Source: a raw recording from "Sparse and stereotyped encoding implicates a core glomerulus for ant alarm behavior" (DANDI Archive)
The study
The authors image calcium in the antennal lobe, the brain's first smell centre, of living transgenic clonal raider ants (Ooceraea biroi) given alarm pheromones, general odorants or paraffin oil (negative control). They ask how alarm pheromones are represented across glomeruli and how alike this is between individuals.

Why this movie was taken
It is one of many recordings, from the general odorant set; this worker (ant 5, 11 October 2022, 60 days adult) received 48% isopropanol from 2.3 to 7.3 s. Olfactory sensory neurons express GCaMP6s (ObirOrco-QF2, 15xQUAS-GCaMP6s), brighter when calcium rises. Right antennal lobe; up is lateral, right is anterior, though the picture may be rotated or mirrored. Left panel: fluorescence, dim planes brightened. Right panel: largest dF/F among the planes against the first two volumes, black 0% or less to white +164%; falls are not shown, and movement or depth drift can cause speckle, patches or bright edges. Maximum projection of 8 of 33 planes (35-140 µm deep, 15 µm apart), so depth is lost. Sideways shifts corrected per plane; bleaching not corrected. 40 volumes at 0.83 per second, 0-47.18 s; 0.385 µm per pixel.

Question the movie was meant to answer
Does fluorescence in the antennal lobe change around the isopropanol stimulus and, if so, where, when and for how long?

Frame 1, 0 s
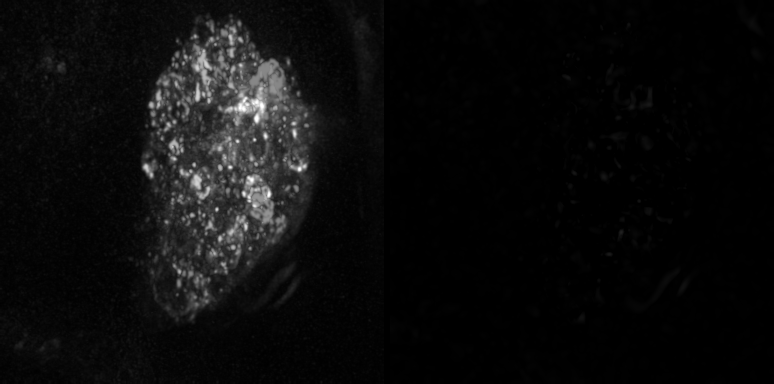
The antennal lobe is at rest, about two seconds before isopropanol arrives. GCaMP6s sits in Orco-expressing olfactory sensory neurons, so the glow comes from their axons and terminals, not from the projection neurons and local interneurons they contact. From other work, each neuron's cell body lies in the antenna, and axons of neurons with the same receptor generally converge on one glomerulus; the clonal raider ant has roughly 500. An odorant that activates a receptor opens Orco-containing channels and the neuron fires. Spikes then open calcium channels in the terminals, driving transmitter release and brightening GCaMP6s, so an odour should appear as a set of lit glomeruli.

The fluorescence fills the lobe with fine bright grains and a few larger, rounded patches, probably dense terminal clusters or glomeruli superimposed from several depths. This brightness mixes sensor amount with resting calcium, so it does not by itself indicate activity. The dF/F map is almost black, with only faint specks and edges, as expected for a volume that helps define its own baseline. No glomerulus stands out as active. Isopropanol now tests which inputs, if any, rise above this baseline, and for how long.

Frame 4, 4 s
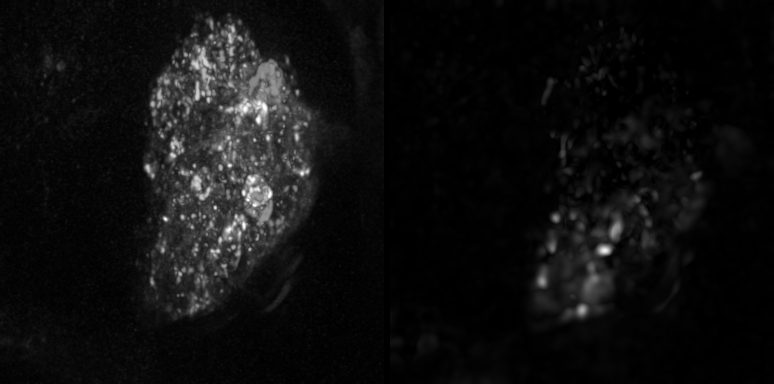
The antennal lobe brightens as isopropanol is switched on, but at this stage brain movement explains the change at least as well as calcium in sensory terminals. The rise appears in the volume starting at 2.4 s, only 0.1 s after onset, which leaves little time for odour to travel to the antenna and drive firing. That is also the first volume outside the dF/F baseline, so any shift of the brain would show from here. In this ant's 3-hexanone recording glomeruli first lit at about 3.6 s, and in similar recordings responses are typically not detected in the first five volumes (PMC11265976).

If the stated orientation holds, the rise is concentrated at the medial end of the lobe. Several compact, rounded spots strengthen there between about 2.4 and 3.6 s without changing place, amid a broader haze, and more join at the lobe's edge. These could be glomeruli, with deeper ones blurred beneath, and slow GCaMP6s kinetics would add to any climb. But thin streaks and speckle appear over the lateral half at the same time, and dim tissue outside the lobe brightens in step with the haze. A calcium contribution by 3.6 s is possible, not shown; a signal that keeps its shape while the surrounding tissue shifts would be stronger evidence.

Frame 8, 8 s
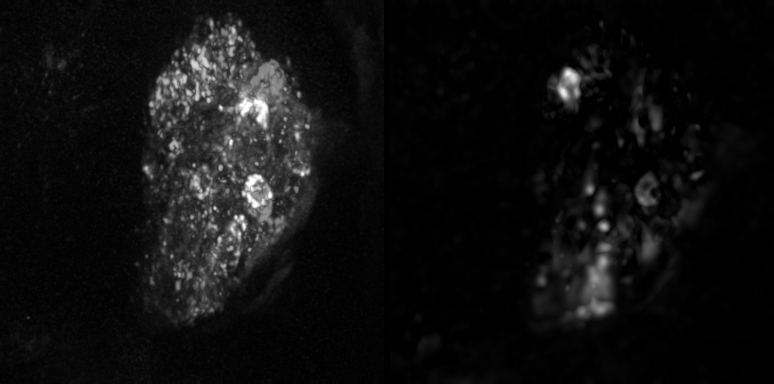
Isopropanol now seems to raise calcium in a few sensory inputs, and the clearest lie outside the medial haze. The best candidate is a rounded glomerulus near the anterior side. Its dF/F appears as a faint ring at 5 s, its raw fluorescence and dF/F rise together around 6 s, and both stay high in the same place through 8 s, when it is roughly a fifth brighter than in volumes where the surrounding tissue looks most alike. The same glomerulus responds strongly to 3-hexanone in another recording of this ant. Its rim brightens more than its core, as expected if sensory terminals pack the periphery, as in most honeybee glomeruli (PMC3807565).

A lateral, posterior cluster starts to brighten at about 5 s, about 2.5 seconds after odour onset, and keeps strengthening past the 7.3 s offset. Lingering odour and slow GCaMP6s could explain this. Curved edges preceded it, so tissue moving into the plane probably adds to it, but its gain also exceeds that of position-matched volumes. A lateral, anterior patch shows faintly from 6 s.

The medial haze dips at 5 s and then returns, so depth shifts probably contribute there. The strongest medial spot stays compact until 7 s, then fades by 8 s; the medial grain pattern changes too, so that loss is not clean evidence of calcium recovery.

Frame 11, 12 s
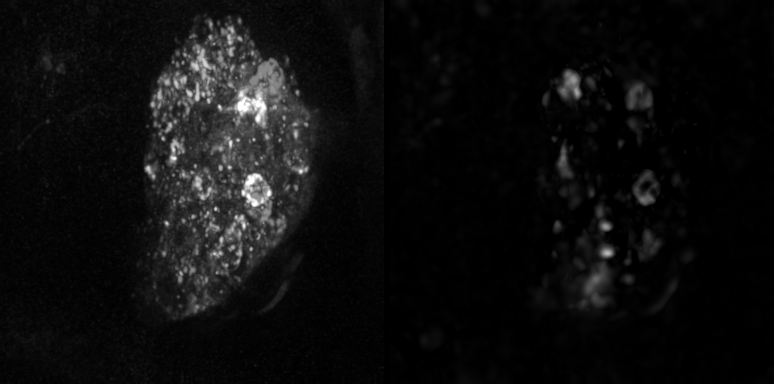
The sensory inputs that brightened during isopropanol now recover at different rates. The medial haze drops sharply between 8 and 10 s and remains weaker at 12 s. Terminals clearing calcium as firing slows would fit, but the tissue outside the lobe dims at the same step, so depth movement could account for some of the loss. The lateral, posterior cluster dims over the same interval yet is still clearly raised at 12 s.

The anterior, ring-like glomerulus also outlasts the odour: its rim is still raised at 12 s in raw fluorescence and dF/F, nearly five seconds after offset, while the haze around it has roughly halved. That favours calcium in its own terminals. GCaMP6s decay alone would probably be faster, which suggests lingering odour or continued firing, with depth offset adding to it. Its dip at 11 s and return at 12 s coincide with pattern changes across the lobe, more like movement than a second response.

One compact medial spot also persists. Its neighbour, the strongest spot until 7 s, faded by 10 s and returns at 12 s, and the lateral, anterior patch first seen faintly at 6 s strengthens. Both change with the grain pattern around them, so neither can be assigned to isopropanol with confidence.

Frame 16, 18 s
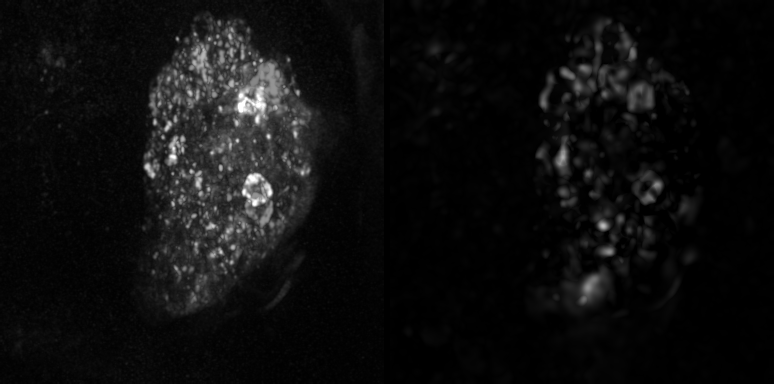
The antennal lobe shows no clear new odour response here; five to eleven seconds after isopropanol ended, tissue movement explains most of the change. The pattern alternates: speckle and curved edges spread at 13 and 15 s, the map at 17 s looks much like that at 12 s, and the edges return by 18 s. Terminal calcium would be unlikely to switch so many sites together, whereas a brain shifting in depth would. The medial haze almost vanishes at 17 s and returns at 18 s, so its earlier fall is weaker evidence of calcium recovery than I suggested.

Beneath that movement the anterior, ring-like glomerulus loses raw brightness slowly, though it stays brighter than before the odour, and the lateral, posterior cluster fades too. Slow decline at both sites fits calcium clearing after a response. Two compact medial spots and the lateral, anterior patch also persist. The patch was faint during the odour and strengthens well after offset as the tissue shifts, so it is uncertain evidence of a direct odour response. A posterior spot peaks around 13–15 s, then weakens, also long after offset. Continued firing is possible there, but a lasting depth offset is at least as likely.

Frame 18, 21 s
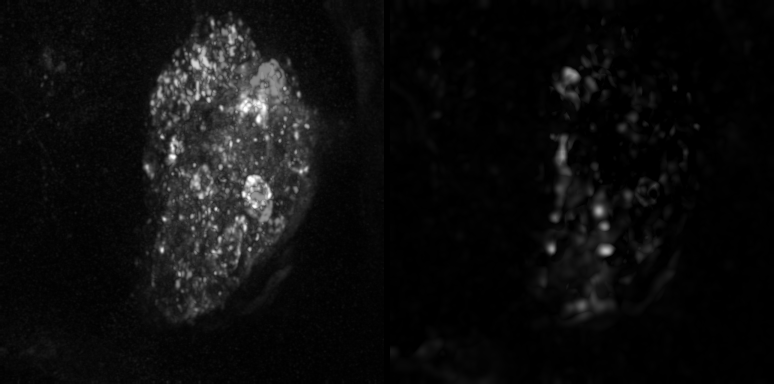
The antennal lobe has probably swung back to about the depth it held during the odour, because inputs rise and fall together with no new stimulus. Within about one volume after 18 s, the lateral, anterior patch vanishes, the medial haze weakens and the anterior glomerulus's ring fades to a faint trace. By 21 s the raw fluorescence again shows the outlines of rounded glomeruli toward the medial lobe that were visible at 8 s, and edges outside the lobe change, as expected of a shift in depth.

The return allows a useful comparison with 8 s. At this similar position the anterior glomerulus is about a tenth dimmer in raw fluorescence, and the lateral, posterior cluster and the medial haze about a sixth dimmer, so all three were probably raised by calcium during the odour and have since largely recovered. The glomerulus stays bright in raw fluorescence, so what remains is mostly resting sensor.

Two compact medial spots remain in place, although one dims at 19 s and recovers. The third spot beside them and the lateral, posterior cluster, both bright at 8 s, strengthen again, and a medial, posterior site appears. At 13 s after offset, tissue returning to the same planes explains these better than direct isopropanol responses; spontaneous firing remains possible.

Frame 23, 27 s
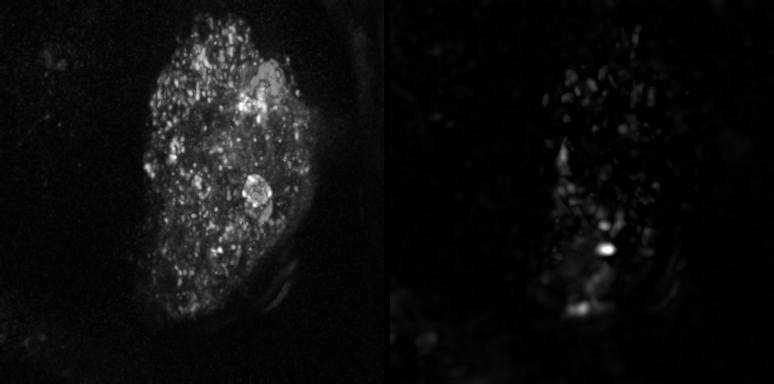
The antennal lobe still gives no clear sign of a new isopropanol response, but one small medial site stands out increasingly, almost 20 s after the odour ended. The stronger of the two persistent medial spots dims at 22–23 s, recovers by 24 s and nears the top of the dF/F scale at 27 s, while its neighbour stays fairly steady. Terminals of one receptor type firing spontaneously could do this. So could a bright cluster of sensor-rich terminals moving into a plane, and I favour that because the haze and the lobe's medial edge also vanish around 23 s and then return at 25 s.

The lateral, posterior site breaks up within one volume of 21 s, and the medial, posterior one and the third compact spot are also largely gone by 24 s, so they were short-lived and probably products of movement. The anterior glomerulus remains bright in raw fluorescence with only a faint dF/F rim, consistent with mostly resting sensor.

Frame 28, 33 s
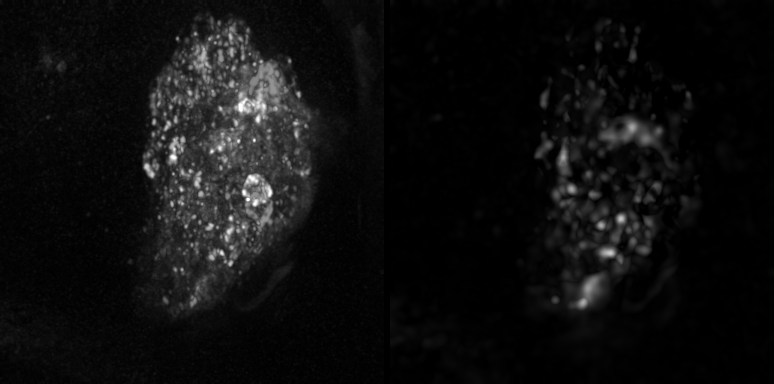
The antennal lobe's sensory terminals probably shift in depth again here, with no clear sign of a new isopropanol response some 25 s after the odour ended. Many small sites across the middle and medial lobe brighten from about 30 s and spread markedly by 33 s. A broad patch lateral to the anterior glomerulus also grows. It lies some 12–14 µm medial to the patch lost after 18 s, so it is probably a different structure. The raw grain pattern and faint tissue edges outside the lobe change as well, which favours movement over synchronized firing of many receptor types, although spontaneous activity could contribute.

The strongest medial spot stays near the top of the dF/F scale through 31 s, even while the haze at the lobe's medial edge almost vanishes at 30 s and returns. That independence makes local calcium somewhat more plausible than I allowed at 27 s. Its steep fall by 33 s could be calcium clearing after firing stops, but it coincides with the lobe-wide change, so terminals leaving the plane are at least as likely.

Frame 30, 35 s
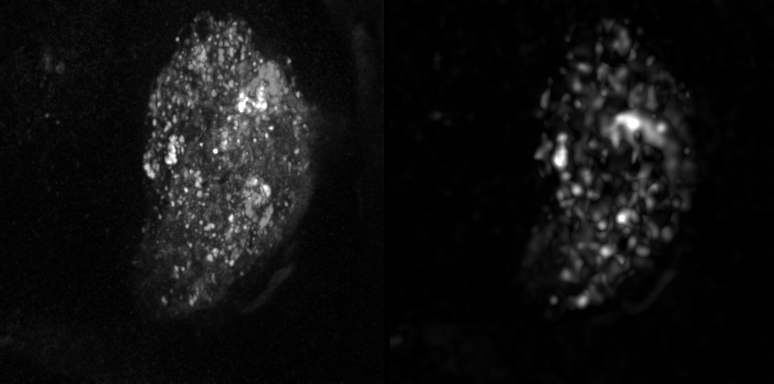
The antennal lobe is probably moving to a still more different depth, about 28 s after isopropanol ended, rather than responding again. The best evidence is the anterior glomerulus. Its rounded outline, clear at 33 s, dims and breaks up by 35 s, and since its brightness was mostly resting sensor, a calcium change would hardly erase its shape. Over the same two volumes dF/F spreads into the lateral half and the medial haze fades further, so gains and losses occur together, as when some terminals enter the planes and others leave.

The strongest gains are local. The patch lateral to that glomerulus sharpens into an arc near the top of the dF/F scale, extending along the anterior side, and a compact cluster at the posterior edge brightens steeply by 34 s in raw fluorescence too. Spontaneous firing could add to either, but both rise with the lobe-wide change, so their size is not evidence of strong odour input.

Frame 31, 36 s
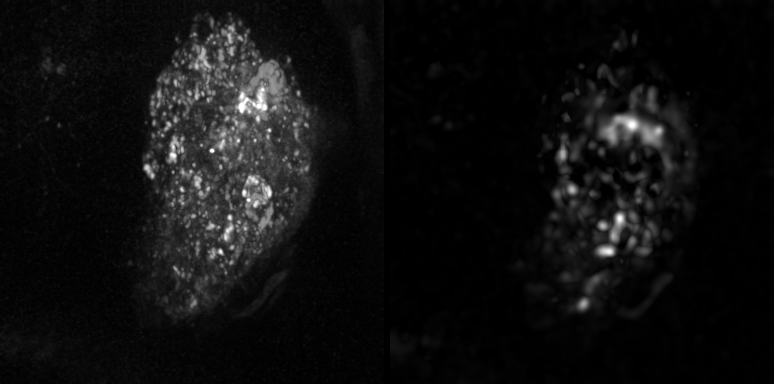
The antennal lobe has probably moved part of the way back toward its earlier depth, which would explain why many apparent inputs weaken within about one volume, 29 s after isopropanol ended. The anterior glomerulus regains its rounded, bright-rimmed outline in raw fluorescence without a matching rise in dF/F. Its break-up at 35 s was therefore most likely resting sensor leaving the planes, as I suggested. Speckle over the lateral half fades at the same time, and the compact posterior cluster drops sharply in both raw fluorescence and dF/F. Calcium clearance could contribute to that drop, but the shared timing favours movement.

The arc lateral to the anterior glomerulus persists and broadens slightly, although its brightest part shrinks. Surviving this partial return makes local calcium a little more plausible there, but a remaining depth offset could also hold it up. Several medial terminal sites brighten as others fade. Such mixed gains and losses still give no clear evidence of a renewed odour response.

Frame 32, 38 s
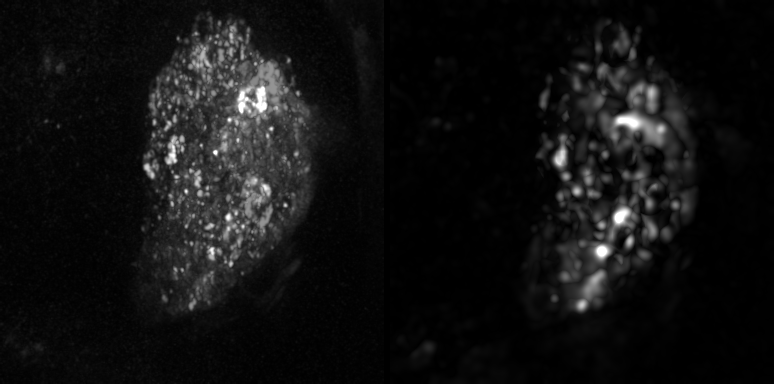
The antennal lobe has probably swung back toward the depth it reached at 35 s, so its apparent inputs rise again about 31 s after isopropanol ended. The anterior glomerulus dims and loses its crisp rim in raw fluorescence as speckle returns across the lobe and the compact posterior cluster brightens in both raw fluorescence and dF/F. This repeats the pairing seen at 35 s, which strengthens movement as the main cause: an odour response would not be expected to erase a resting glomerulus each time. The curved tissue edge outside the medial, anterior border also fades, while the medial haze returns.

The arc lateral to the glomerulus becomes sharper and brighter on its posterior side. Because its brightest part shrank at 36 s and now grows with the shift, the case for local calcium is weaker than I suggested. Two medial sites reach the top of the dF/F scale, but one changes from elongated to round, as if different terminals had entered the plane. Spontaneous firing could still contribute.

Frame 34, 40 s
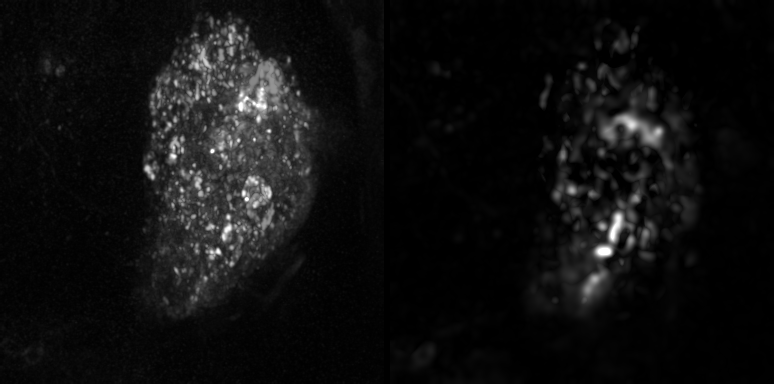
The antennal lobe has probably returned to roughly its 36 s depth, almost 33 s after isopropanol ended, with no clear sign of a new response. It holds nearly still through 39 s, then shifts within one volume: the anterior glomerulus regains its crisp rim in raw fluorescence without a matching dF/F rise, while the compact posterior cluster and much of the lobe-wide speckle fade. One medial site, elongated at 36 s and round at 38 s, is elongated again, as expected if the same terminals re-enter the planes. Calcium changes alone would hardly restore both shapes together.

The lobe therefore seems to move between at least two positions rather than drift steadily. Muscle contraction or gut movement in the living ant could cause this, but neither is visible. The arc lateral to the glomerulus survives again, dimmer and more evenly lit; some local calcium elevation remains possible, although its changing peak follows the movement.

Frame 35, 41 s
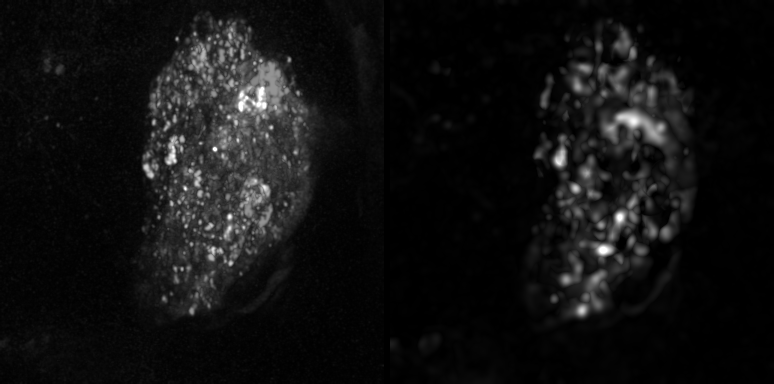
The antennal lobe has probably swung again toward its 35 and 38 s depth, about 34 s after isopropanol ended, and shows no sign of renewed odour input. Within one volume the anterior glomerulus loses its crisp rim in raw fluorescence, the compact posterior cluster brightens in both raw fluorescence and dF/F, and the elongated medial site shrinks to a round spot, the same combination as before. Speckle spreads across the lateral and medial ends together, which would require many receptor types to fire at once if it were calcium.

The position is probably not identical to 38 s: a folded tissue edge now shows outside the medial, anterior border, and the medial haze breaks into small grains instead of returning. My two-position picture is therefore too simple.

The arc lateral to the glomerulus stays bright and becomes smoother and more continuous. Some local calcium elevation remains possible, but its start long after the odour argues against a direct response.

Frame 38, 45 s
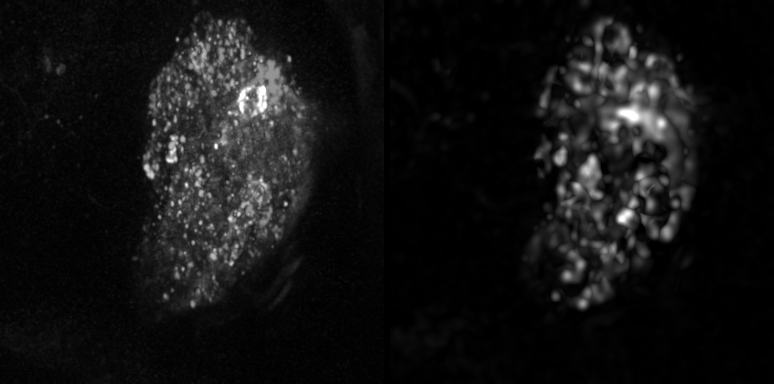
The antennal lobe passes through intermediate depths and then reaches one not seen before, about 38 s after isopropanol ended. At 42 s the combination I relied on comes apart: the compact posterior cluster dims and the round medial site becomes elongated, as at 36 and 40 s, but the anterior glomerulus stays dull without a crisp rim, much as at 41 s. By 45 s that glomerulus breaks into grains more completely than before, and raw fluorescence dims around it. The posterior cluster stays dim this time, so the lobe occupies several positions and does not simply alternate.

Other structures support a new section through the tissue: a lateral glomerulus near the arc changes from bright fragments to a nearly closed ring over 44 and 45 s, a mid-posterior patch, faint since about 39 s, becomes prominent, and one of two strong medial spots vanishes within one volume.

The arc strengthens at 42 and 44 s despite the reversals, so some local calcium remains plausible, but its start long after offset still argues against a direct odour response.

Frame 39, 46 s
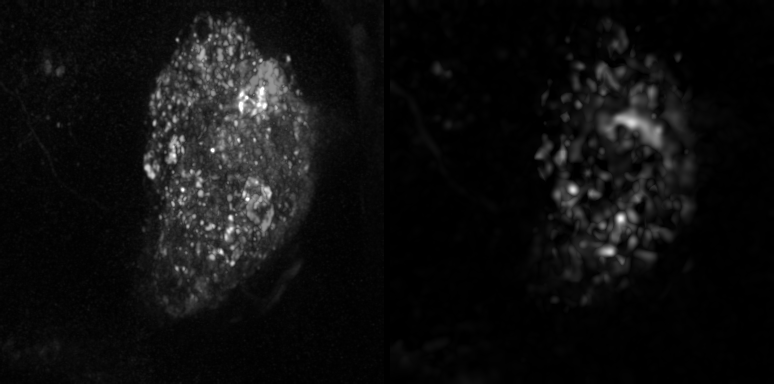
The antennal lobe has probably left its 45 s position and moved back toward the 36 and 40 s depth, about 39 s after isopropanol ended, so many apparent inputs fade together. Within one volume the anterior glomerulus regains its rounded outline in raw fluorescence, the lateral glomerulus near the arc breaks from a ring into bright fragments, and the mid-posterior patch disappears. The missing strong medial spot returns while its neighbour shrinks. A thin process outside the posterior border, perhaps a trachea or neurite, glimpsed at 40 and 42 s, now shows most clearly, so tissue beyond the lobe has changed plane too. Calcium clearance alone would not restore one glomerulus while breaking up another.

The arc persists, but its bright peak drops and its shape becomes smoother. Some local calcium elevation remains possible there, though its height still depends on position. Near the end of the recording, the anterior glomerulus and the lateral, posterior cluster of 5–8 s remain the likeliest isopropanol responses; movement makes the still earlier medial rise less certain.

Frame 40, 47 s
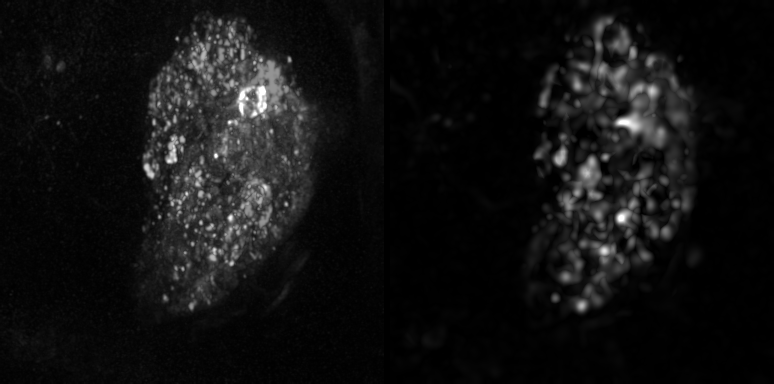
The antennal lobe has probably swung back toward its 45 s position, so the recording ends, 40 s after isopropanol stopped, with movement still dominating. Within one volume the lateral glomerulus regains its nearly closed ring in raw fluorescence, the mid-posterior patch reappears, one strong medial spot dims sharply and the anterior glomerulus becomes grainier. This repeats the 45 s combination, so that position was not a single excursion. Elsewhere a round posterior spot vanishes as a ring-like outline and a bright spot appear at the medial end, probably terminals of other glomeruli entering the planes.

The arc contracts to a sharp posterior peak as its anterior arm fades. Such reshaping fits a changing section through one structure better than calcium spreading or clearing, although some local elevation cannot be excluded.

Overall, the anterior glomerulus and the lateral, posterior cluster are the best candidate isopropanol responses: they brighten from about 5–6 s, outlast the odour and fade by about 20 s beyond what position explains. The medial rise from 2.4 s is probably part movement, and the later, brighter signals should not be read as a prolonged odour response.

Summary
Odorant receptors in the ant's antennae drive olfactory sensory neurons, whose axon terminals in antennal lobe glomeruli take up calcium as they fire; GCaMP6s reports this input, not the projection neurons' output. At 0 s the lobe was near baseline. In the volume starting at 2.4 s, just after isopropanol onset at 2.3 s, compact spots and a haze brightened at the medial end, if the stated orientation holds, while tissue outside the lobe also changed. A lateral, posterior cluster and an anterior, ring-like glomerulus followed from about 5–6 s, stayed raised after offset at 7.3 s and faded slowly until about 20 s. The medial haze fell between 8 and 10 s, although it later returned repeatedly. From about 12 s, groups of sites rose and fell together as glomerular outlines and tissue outside the lobe changed, so the brain was probably shifting in depth; at 21 s it briefly regained the position it had at 5–8 s. A strong medial spot peaked around 27–31 s, and an arc lateral to the anterior glomerulus appeared by 33–35 s and lasted to the end. From 35 to 47 s the lobe apparently moved among several positions, with the same structures leaving and returning.

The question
The movie answers this partly. Fluorescence does change around the stimulus. The best candidate responses are the anterior glomerulus and the lateral, posterior cluster: both rise by 6 s, exceed volumes with similar-looking surroundings by roughly a fifth and a quarter to a third, and return to that level at about 19–23 s, some 12–16 s after offset. When the lobe regained its odour-time position at 21 s, both were dimmer than at 8 s, as a passing calcium rise predicts. The same anterior glomerulus responds to 3-hexanone in this ant. The medial haze was also dimmer at 21 s than at 8 s, so calcium probably contributed to it, but its onset and duration are unsafe: it starts in the first volume outside the baseline, within little more than a second of the odour switching on, and tracks tissue outside the lobe. Stronger signals at 33–47 s come long after offset and are mostly movement. A weak response is plausible at this age: in other work, 48% isopropanol activated the lobe broadly in young workers but far less in 60-day-old ones (PMC11265976). One trial cannot establish isopropanol specificity.

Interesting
1. The anterior glomerulus outlasts the odour by more than ten seconds, and it also stays raised for tens of seconds after 3-hexanone in this ant. Lingering odour or sustained firing of one receptor type could explain this. I am fairly sure of the slow decline, not its cause. Recording spikes from the antenna while measuring odour at the ant would test it.

2. That glomerulus has a brighter rim than core (18 and 40 s), and a lateral one forms a nearly closed ring at 47 s. Sensory terminals may pack the periphery and leave the core to other neurons, as in most honeybee glomeruli (PMC3807565). I am moderately sure of the rim, less of the cause. Finely spaced stacks with synaptic and projection neuron labels would test it.

3. The lobe seems to revisit several depths (35–47 s), yet the arc persists through these reversals. Muscle contraction or gut movement could push the brain, while some terminals hold elevated calcium. I am fairly sure of the motion, not its source, and have low confidence in the calcium, because the arc's peak and shape follow the movement. Faster volumes with a calcium-insensitive marker, body video and paraffin oil trials would separate firing from motion.

